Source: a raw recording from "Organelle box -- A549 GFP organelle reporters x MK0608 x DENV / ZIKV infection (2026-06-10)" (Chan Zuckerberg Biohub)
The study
Live A549 human lung adenocarcinoma cells carrying one GFP organelle marker and one mCherry virus reporter are imaged in 3D every 6 h by spinning-disk confocal. Wells combine dengue, Zika or no infection with MK-0608, an inhibitor of viral genome replication, or its solvent DMSO.

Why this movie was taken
It is one field from well 03, uninfected with DMSO, a control for the infected and drug-treated wells; nobody chose it for what it shows. Top left: GFP-TOMM20 (mitochondrial outer membrane), a maximum projection that may not span the cells' whole depth. Top right: label-free phase, one plane. Bottom left: mCherry pAL17, a Zika translocation sensor; from general knowledge, such sensors are anchored in the endoplasmic reticulum and move into the nucleus once cut by the viral protease. Bottom right: merge, GFP green, mCherry magenta. Four frames, at 0, 6, 12 and 18 h after the first; 0.352 µm per pixel. Contrast is fixed, fluorescence is shown with gamma 0.7, and the brightest parts can saturate. Bleaching, drift and focus are uncorrected. Cells can move, divide or detach unseen between frames. Fields of one well may overlap and are not independent replicates.

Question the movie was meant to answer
Without virus or drug, how do the cells, their mitochondria and the sensor signal look over 18 h, and does anything change?

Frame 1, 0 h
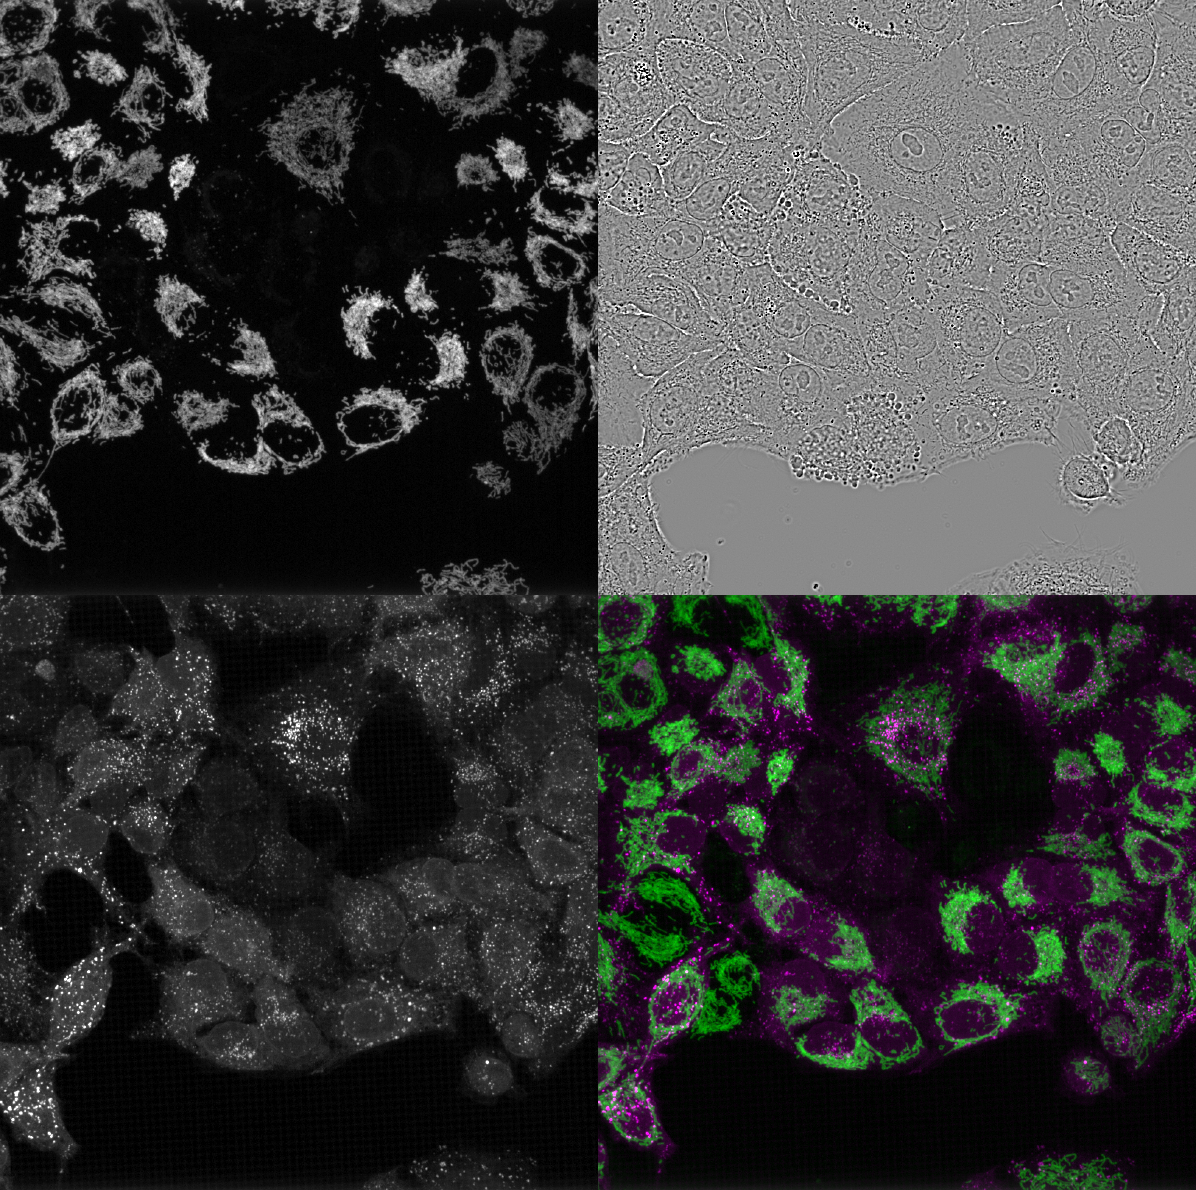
A549 cells, an epithelial line derived from lung adenocarcinoma, form a spreading sheet with a free edge over bare substrate. TOMM20, a receptor of the protein import complex, marks the outer membrane of their mitochondria, which constantly fuse, divide and travel along microtubules. The sensor should stay tethered to the ER until Zika protease frees it to enter the nucleus. With no virus or drug here, the series tests how much cell shape, mitochondria and sensor vary on their own.

The sheet looks largely healthy: most cells are flat and closely joined, with clear nuclei and nucleoli in phase. Mitochondria form tubular networks that ring the nucleus or gather as a dense cap on one side, with no widespread fragmentation. Two rounded cells of similar size touch at the margin, both carrying GFP and sensor and anchored by thin fibres; they could be sisters just leaving division, though weak attachment or early death could look alike. Some cells are packed with vesicles or droplets, whose contents phase cannot identify.

Marker expression is mosaic: several cells lack detectable GFP, sensor or both. The sensor gives a diffuse signal plus bright puncta, perhaps aggregates or lysosomal material; the puncta are coarsest in a few margin cells. The diffuse signal also overlies many nuclei at about the strength of their surroundings, without the strong nuclear concentration expected after cleavage; this faint nuclear-region signal is therefore part of the uninfected baseline.

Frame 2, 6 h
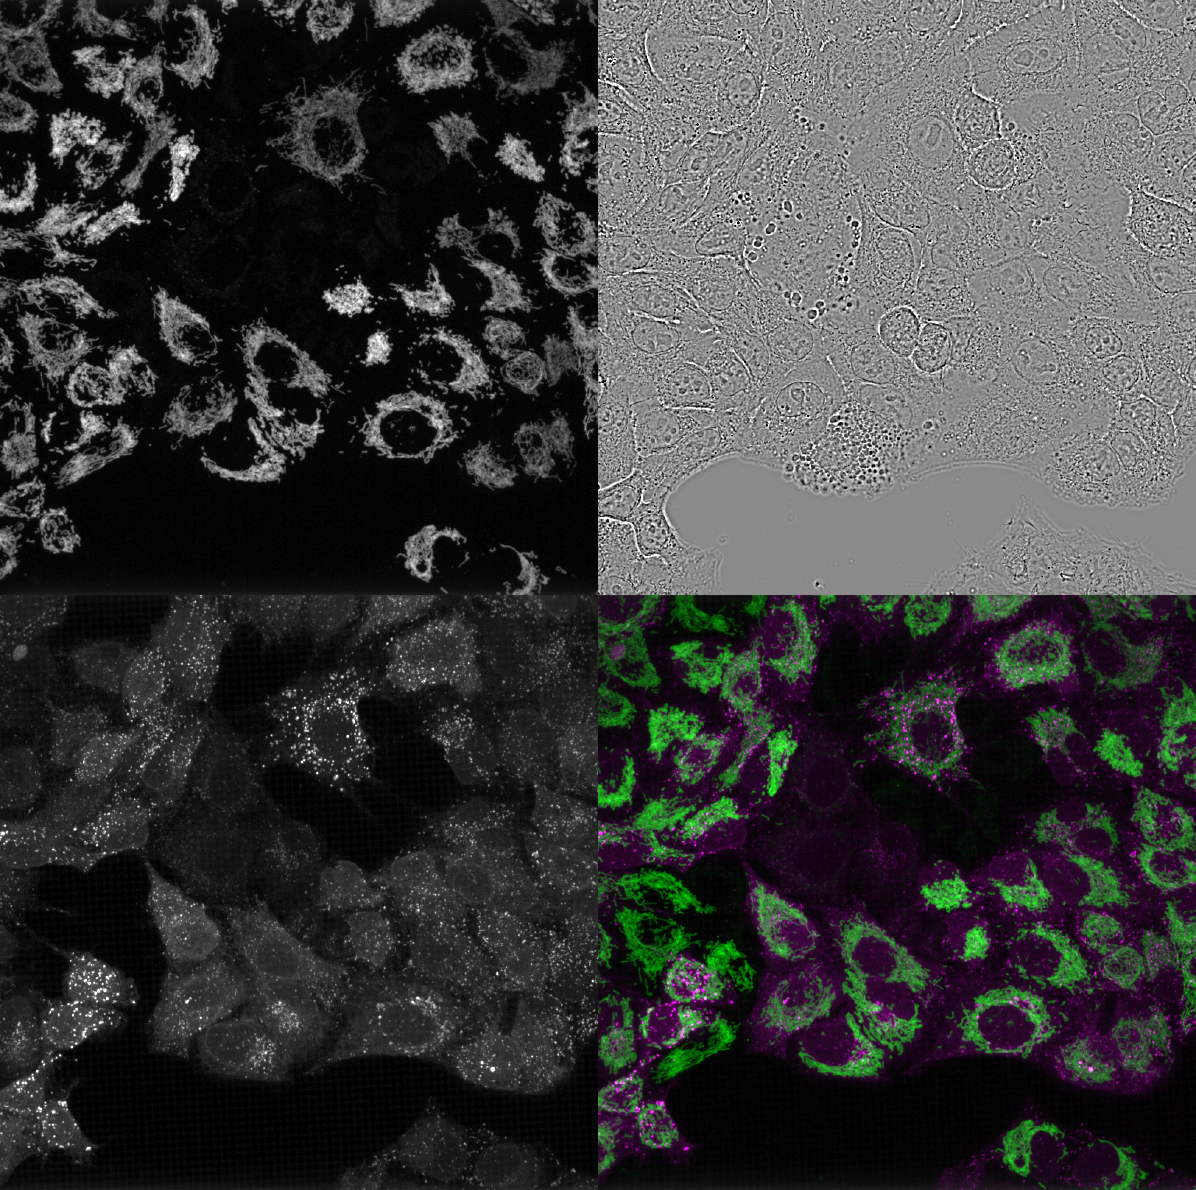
The sheet spreads into the open substrate, and its cells rearrange without any sign of general stress. On one side of the gap the margin has pushed forward as a broad, thin lamella, and the cells facing it have advanced too, so the bare area in view falls from about 6,500 to 4,600 µm². Actin-driven protrusion probably powers this. Where two rounded cells touched at the margin, two flattened cells now lie side by side. They have probably respread, which fits sisters finishing division and makes death less likely, although identity is uncertain across 6 h.

Division probably continues. At the flank of the gap, one cell full of coarse sensor puncta has given way to two smaller, touching cells with the same coarse puncta, as if daughters shared them; its similar neighbour may have done the same, although cells could also have entered there from outside the view. Two close pairs of small, rounded cells have appeared inside the sheet. Both pairs lack clear GFP, as expected of sisters from unlabelled mothers, so recent division is plausible but was not seen.

Mitochondria stay largely tubular while caps and rings shift around nuclei, and a few cells hold compact clumps. The sensor keeps its puncta and diffuse signal, with no new nuclear concentration, consistent with absent protease. One large, strongly punctate cell now has its puncta spread more widely around its nucleus.

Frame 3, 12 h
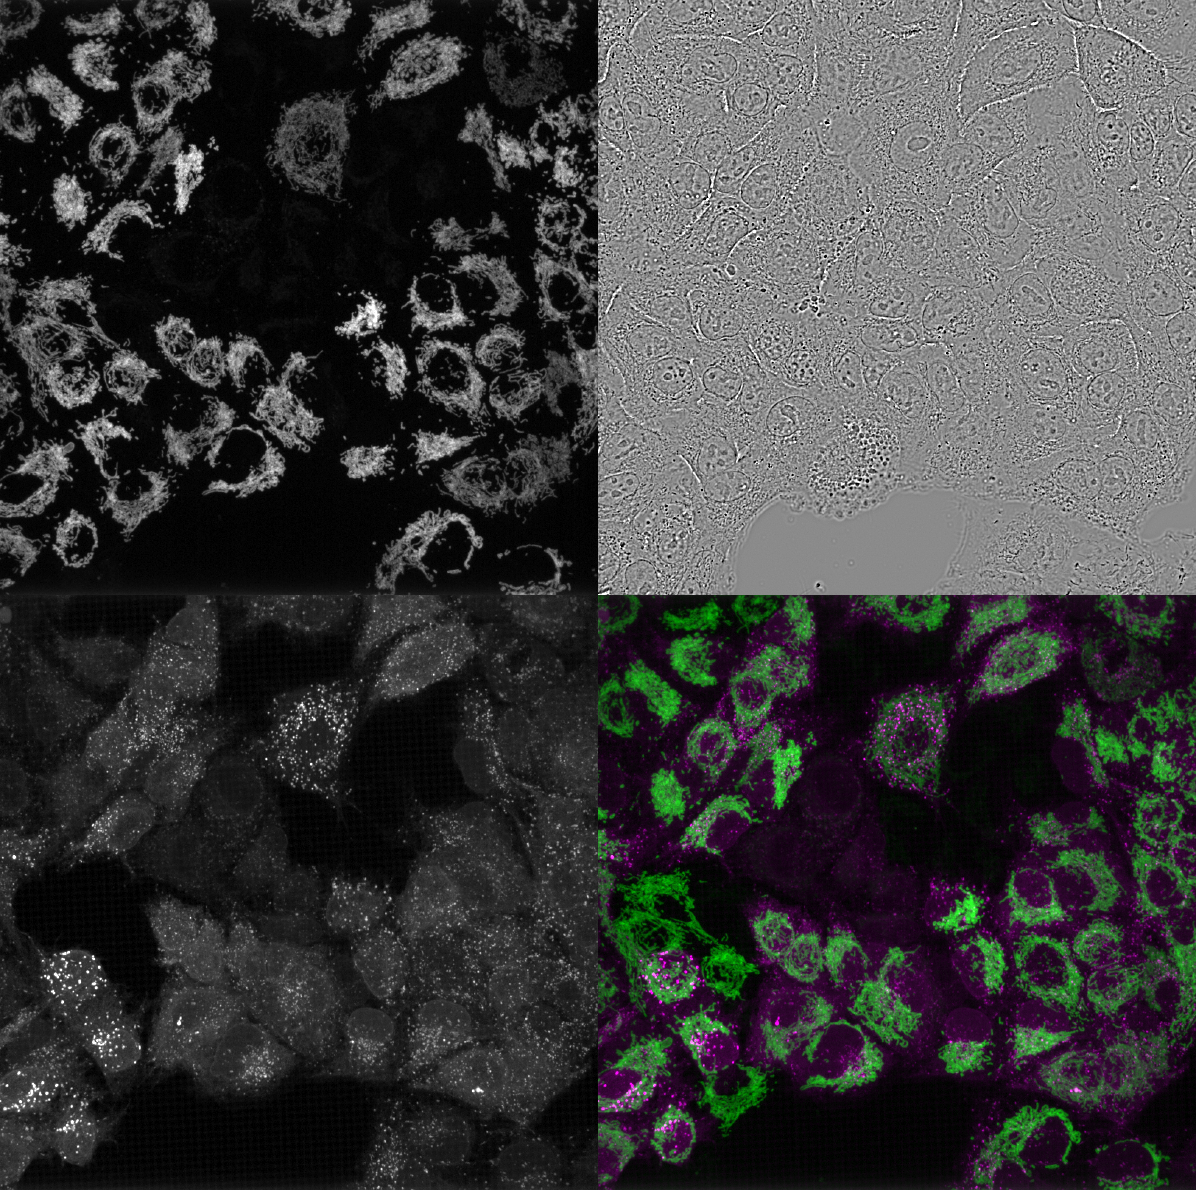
The sheet is closing its gap: cells on opposite sides have met along part of their margins, splitting the bare area into a larger pocket of about 2,100 µm² and a small remnant of about 160 µm². Protrusion and crawling probably drive this, perhaps helped by added cells. Both pairs of rounded cells inside the sheet have been replaced by flat, joined cells, which fits daughters respreading after mitosis, although identity is uncertain.

Two further divisions are plausible but unseen. One elongated GFP-positive cell has given way to two small, touching cells, each with mitochondria wrapped around its nucleus; near the margin, a large mitochondrial ring has given way to two compact clumps. Elsewhere tubules persist without general fragmentation. The droplet-packed margin cell remains attached.

The coarse sensor puncta in the cells at the flank of the gap have not clearly grown, but in several of these cells they now gather beside the nucleus instead of lying scattered. Transport toward the cell centre, as lysosomes or aggregates undergo, would explain this, though the movie does not identify the compartment. Some puncta overlie nuclei in projection, but there is no clear, uniform nuclear concentration suggesting cleavage.

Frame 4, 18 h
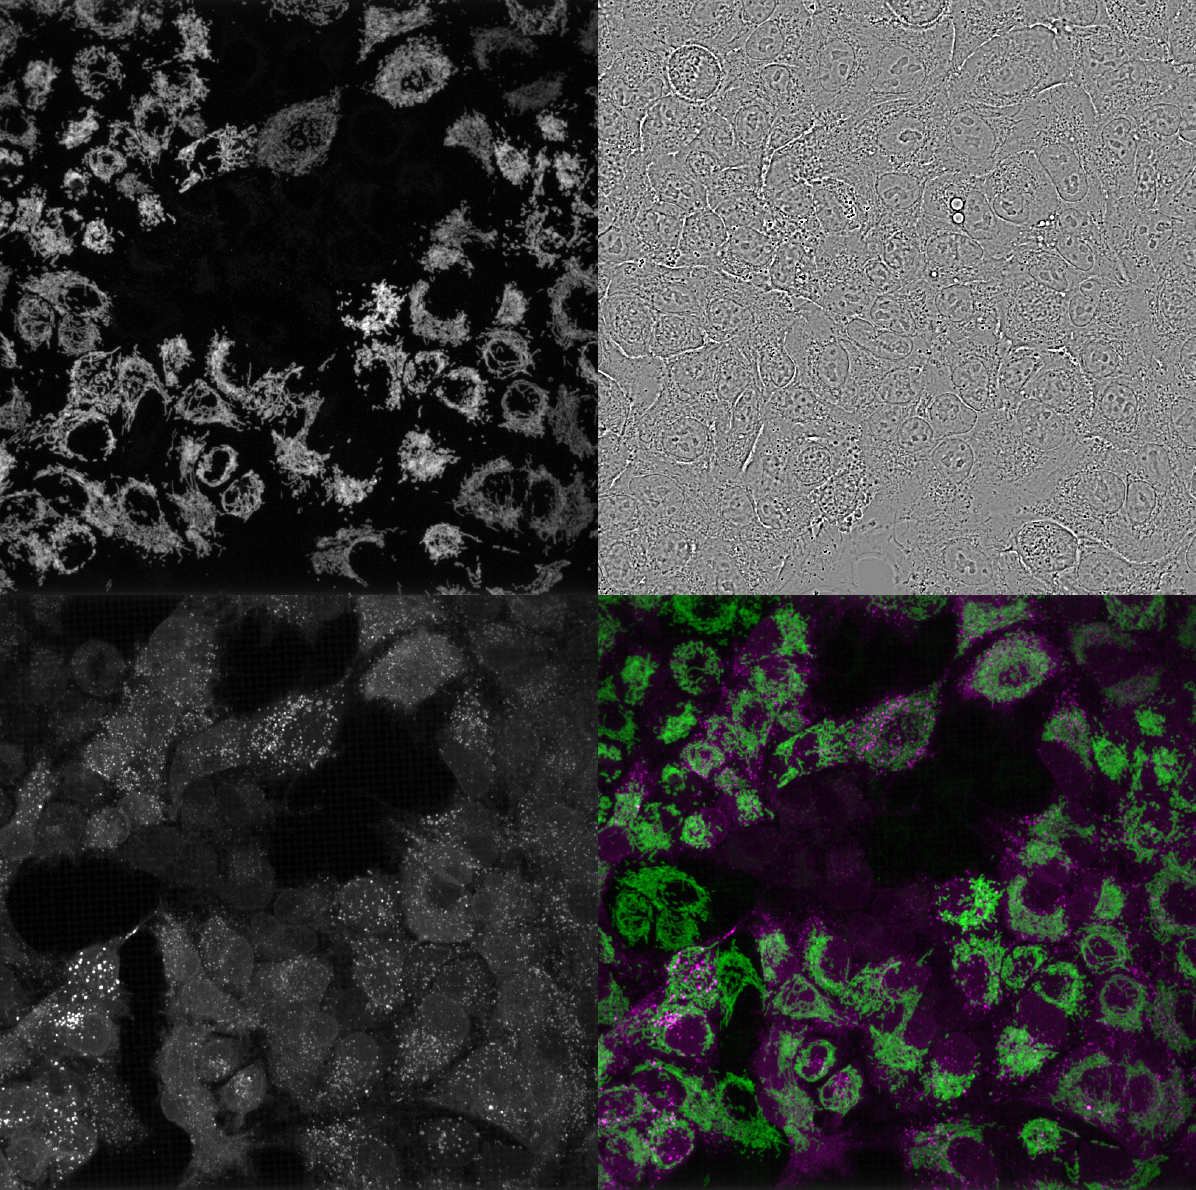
The sheet has nearly sealed its gap: flattened cells now cover most of the former pocket, leaving only about 100 µm² bare in view. Spreading and crawling probably continue to do this, with division adding cells.

The droplet-packed margin cell, which had one large mitochondrial ring, has given way to two small, touching cells, each with its own ring, some droplets and a cluster of sensor puncta. Unseen division that shared this content between daughters is plausible. In the group that carries GFP but no sensor, one cell has likewise given way to two small neighbours, both still without sensor.

One cell is probably caught in mitosis: it is round with a sharp border, its mitochondria ring a cleared centre, and the sensor is excluded from a central bar, as expected where chromosomes and spindle keep ER membranes out [PMC9066052]. Chromosomes are unlabelled, so the stage, probably metaphase, is an inference. A second rounded cell near the closed gap shows no such bar and could be entering or leaving division, weakly attached or dying.

Mitochondria stay mostly tubular. One compact clump seems to have opened into a loose network, while a few cells hold shorter rods, perhaps from local fission; there is no sheet-wide fragmentation.

The sensor's brightest puncta remain confined to a few cells, some still clustered beside the nucleus, and no clear nuclear accumulation develops. Over 18 h, uninfected cells therefore spread, probably divide and redistribute puncta without a cleavage-like sensor response.

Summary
A549 cells hold together as an epithelial sheet and spread where substrate is bare, probably by actin-driven protrusion and crawling. The bare area in view shrinks almost steadily, from about 6,500 µm² at 0 h to 4,600, 2,200 and 100 µm² at 6, 12 and 18 h; cells from opposite sides have met by 12 h. Division probably adds cells in every interval: a cell with coarse sensor puncta at 0 h becomes two by 6 h, two close pairs of rounded cells at 6 h are flat by 12 h, and a droplet-packed margin cell at 12 h is replaced by two small neighbours at 18 h. No separation of daughters was caught, but one round cell at 18 h, with sensor excluded from a central bar, is probably in metaphase.

TOMM20 shows mitochondria as tubular networks, rings or perinuclear caps throughout. They rearrange between frames, and a few cells hold compact clumps or shorter rods, but the sheet shows no general fragmentation.

The Zika sensor, which should stay ER-anchored until viral protease cuts it, gives diffuse signal plus puncta. Puncta redistribute, gathering beside the nucleus in a few cells, without lasting coarsening or clear nuclear accumulation.

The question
The movie answers partly. Without virus or drug, most cells stay attached, spread and probably divide, and the gap narrows in every interval. Mitochondria move and change shape within cells, yet the population remains mainly tubular at every time. The sensor shows no cleavage-like nuclear concentration: in 22 of 24 nuclei sampled, its diffuse signal is about 0.8 to 1.5 times that of the surroundings. In Zika-infected DMSO cells of the same experiment, bright nuclei reach four to eleven times their surroundings by the last frame, so a response would have been visible. A related ER-anchored flavivirus reporter likewise stayed out of nuclei in uninfected cells [PMC9640912]. Six-hour gaps hide divisions, deaths and identities. Projection cannot separate signal inside nuclei from signal above or below them, and uncorrected focus and bleaching limit intensity comparisons. One field cannot define the well's variation or test the effect of DMSO.

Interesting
1. Droplets behave differently between cells. Large droplets outline a GFP-negative, sensor-dim area with two nuclei inside the sheet at 0 h and are still prominent at 6 h; one row remains at 12 h and few at 18 h. The margin cell instead stays packed until its probable division. Droplets might be consumed, secreted or shared between daughters. Loss is moderately sure, since focus affects their contrast; identity is not. Neutral-lipid and lysosome dyes with imaging every 10 min would test this.

2. Coarse sensor puncta act like an inherited label. Two cells at the flank of the gap carry them at 0 h, about four neighbours there do by 6 h, and the group persists to 18 h; one large cell elsewhere keeps many finer puncta. Overexpressed sensor may aggregate or enter lysosomes and pass to both daughters. The heterogeneity is clear; its cause and the lineage are guesses. LAMP1 and ER co-labelling, lysosome inhibition and imaging every 10 min would separate these.

3. GFP-positive cells without detectable sensor form a small group at 0 h and still sit together at 18 h, when one seems to have become two sensor-negative cells. They could be a clone that lost or silenced the sensor, or untransduced neighbours. The persistence is fairly sure, clonality unsure. Lineage tracking, sorting and sensor DNA and RNA assays would decide.

